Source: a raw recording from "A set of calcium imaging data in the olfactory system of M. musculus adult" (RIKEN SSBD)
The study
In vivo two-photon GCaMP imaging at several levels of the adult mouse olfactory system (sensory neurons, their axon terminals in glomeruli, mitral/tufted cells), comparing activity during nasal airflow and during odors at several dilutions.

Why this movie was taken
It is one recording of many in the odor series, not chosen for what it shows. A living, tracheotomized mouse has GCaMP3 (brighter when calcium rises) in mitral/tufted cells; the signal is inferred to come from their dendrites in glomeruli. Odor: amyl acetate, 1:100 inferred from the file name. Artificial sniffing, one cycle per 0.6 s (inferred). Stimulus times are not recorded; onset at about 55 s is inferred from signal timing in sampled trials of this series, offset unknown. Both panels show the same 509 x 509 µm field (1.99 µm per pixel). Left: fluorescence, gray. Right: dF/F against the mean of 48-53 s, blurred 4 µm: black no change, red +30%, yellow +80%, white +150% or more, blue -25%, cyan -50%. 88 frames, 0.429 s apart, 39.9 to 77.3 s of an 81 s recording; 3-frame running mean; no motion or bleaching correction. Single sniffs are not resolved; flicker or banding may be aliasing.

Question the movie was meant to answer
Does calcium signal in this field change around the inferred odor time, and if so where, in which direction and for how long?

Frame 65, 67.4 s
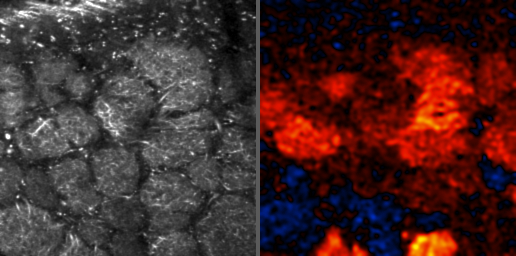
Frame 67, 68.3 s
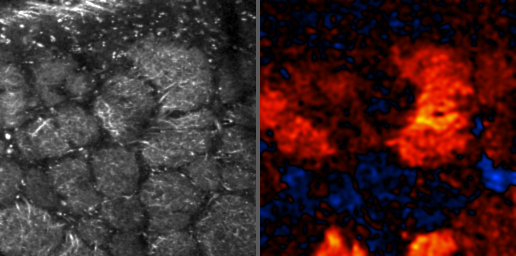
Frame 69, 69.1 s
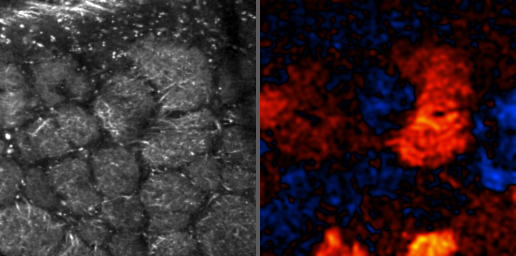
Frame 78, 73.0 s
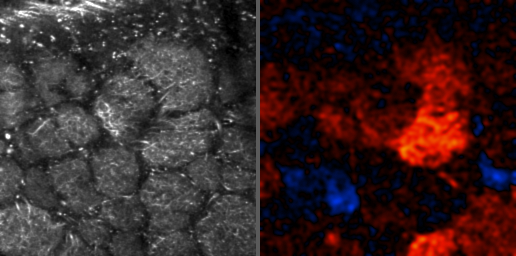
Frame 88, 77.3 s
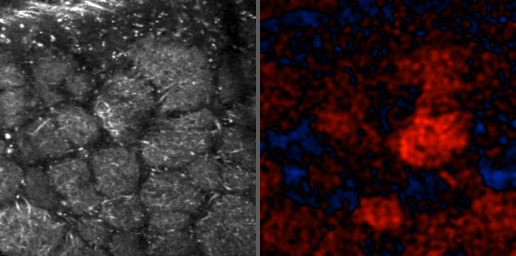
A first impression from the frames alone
Output rises again several seconds after the probable odor offset. Seen: this glomerulus peaks near 60%, falls to about 20-25% late in the odor, dips to about 15% at 68.3 s, then climbs to around 30% by 73 s and holds until 76.4 s, when almost everything else is fading. The notes report the same climb in two repeat trials. Inference: neither indicator decay nor waning odor should produce a rise. Slow release from inhibition, rebound of sensory neurons, or sustained local excitation could. The seconds-long build-up sets it apart from the fast off-responses.

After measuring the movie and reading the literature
One glomerulus brightens again after the odor ends
In one mouse smelling amyl acetate, the calcium signal of one olfactory-bulb unit fell to a low plateau during the odor and then rose again by 8 to 10 points, a few seconds after the odor appeared to stop, in all three trials examined.

Two things limit this report: the tests that could name a cause cannot be run on these files, and the source paper could not be read.

A glomerulus gathers the axons of one receptor type and the dendrites of the output cells that read them. Seen: the one just below the narrow bright band reaches 63% at 56.2 s, sinks to about 22%, and climbs to 31-32% at 71-75 s. In 3 of 3 trials the gain is 8.5-10.2 points, against at most 2.1 in comparable baseline contrasts. Its place repeats within 2 px, and a mask from two trials finds it in the third. Position, puncta and texture are stable. The running mean and blur could soften a step but not create it.

It is not the only region to gain signal. Of 625 blocks, 68 gain more than 5 points in every trial. Fifty-one were suppressed or near baseline and simply recover or go slightly positive. The remaining 17 were still excited, and all 17 are this glomerulus. So the claim is narrow: one already excited glomerulus, three trials, one field. Three of the recovering fields reach half their rise 0.6-1.0 s after the inferred offset; this glomerulus takes about 2.7 s in the aligned mean. Lateness is therefore supported. A gradual build-up is not: ramps from 0.1 to 4 s fit about equally. The dip near 68 s is close to noise.

The first reader argued that waning odor should not cause a rise. That does not follow. If strong odor holds output down, falling odor can restore it; increase-then-decrease concentration curves are reported for mitral/tufted glomeruli (PMC11908152). I give washout recovery about 40%, release from bulb inhibition 33%, sensory rebound 15%. For washout: rapid collapse and an unusually large late signal. Against it: another transient glomerulus never rebounds, early onset does not predict late activity across the field, and two other glomeruli return promptly to near zero. For release: suppressed fields recover by a similar amount; against it, they do so sooner. Whether the rise follows offset or a fixed delay from onset is untested, since trials differ by only about 0.4 s.

The nearest paper opened is PMC3578271: calcium responses to isoamyl acetate offset, tied to offset by varying pulse length, mainly in interneurons. What remains is the later second rise in an excited output glomerulus. I did not find that in the passages read, but an odor-afterimage paper could not be opened. I call it a solid observation and a new case of a known kind.

Deciding experiments: vary odor duration and dilution, record odor at the nose, image sensory terminals in the same glomerulus.

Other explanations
1. Release from, or rebound after, inhibition within the bulb: about 33%. For: fields suppressed in odor recover by 6-13 points after offset, about the size of this rise. Against: they recover at 0.6-1.0 s, this glomerulus at 2.7 s, so one shared release does not explain the delay; bottom-left is suppressed from about 55 s and bottom-centre from about 57 s, so the onset of suppression does not single out one source. Calcium suppression in output cells usually goes with less glutamate input (PMC8059884).
2. Sensory-neuron rebound or after-response without residual odor: about 15%. Sensory terminals not imaged.
3. Fixed delay from onset, valve, or airflow change: about 9%. For: duration barely differs between trials; trial 5 is only about 0.4 s later, too little to test. The mild rise of many bottom blocks would fit some shared change. Against: those rise earlier, and other glomeruli stay flat or decay.
4. Focus, motion, bleaching, display or sampling artefact: about 3%. Bleaching cannot raise signal; see artefact checks. A 0.6 s sniff sampled at 0.429 s aliases to about 1.5 s (inference), not to a lasting step.
5. Two overlapping units at different depths: low; single plane, but early and late textures match (r 0.96).

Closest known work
Nearest: PMC3578271 (opened in passages): calcium responses to isoamyl acetate offset in juxtaglomerular cells, timed to offset by changing pulse length; 2% of responding glomerular regions were OFF. Same: offset-related calcium rise in the glomerular layer. Differs: transient, and mainly interneurons. What is left as new: a later second rise in a mitral/tufted glomerulus already excited by the odor (1 glomerulus, 3 trials).
PMC11908152 (opened in passages): mitral/tufted glomeruli with increase-then-decrease concentration curves; isoamyl acetate among the odors. Differs: separate concentrations, decrease said not to be rapid adaptation; no post-offset climb in the passages read.
PMC8059884 (opened in passages): adapting, facilitating and prolonged post-offset glutamate input to mitral/tufted cells, correlated with their calcium. Differs: odors of 2-4 s, no delayed second rise in those passages.
PMC6397952 (opened in passages): mitral/tufted cells responding to concentration decrements, on the scale of one sniff.
PMC3610170 (opened in passages): apparent offset responses from sniff bursts in awake mice; unlikely with artificial sniffing (inferred).
Nothing matching in passages read: PMC5890244, PMC8127944, PMC7073388, PMC5719977. Patterson 2013 (odor afterimage; full title recalled) was not found or read and may be closer.

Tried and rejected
Rejected: focus or motion; noise (baseline null and cross-trial masks); spill from the band or background (band decays; background subtraction leaves 21.0 to 31.9 in the main movie); one bright dendrite (five strips each gain 5-12 points in 3 of 3 trials).
Processing: the movies are single-plane, with a 3-frame running mean, 4 um blur and colour decoding. These can smooth a step by about one second and blur edges, but not create a sustained 8-10 point rise in one place. They do limit any claim of slow build-up. The detector offset is not subtracted, so percentages are underestimates. The excerpt ends at 77.3 s, so the end of the rise is not seen; the last frames change abruptly in several regions (main movie: this glomerulus falls, bottom-centre rises to 17%) and were left out of the step measure.
Went against my first account: block list in a check covered only blocks excited above 25%, so it hid recovering suppressed fields; a check corrects this. Latency as a sign of sensitivity failed. Ramp duration unresolved. Offset locking untestable.

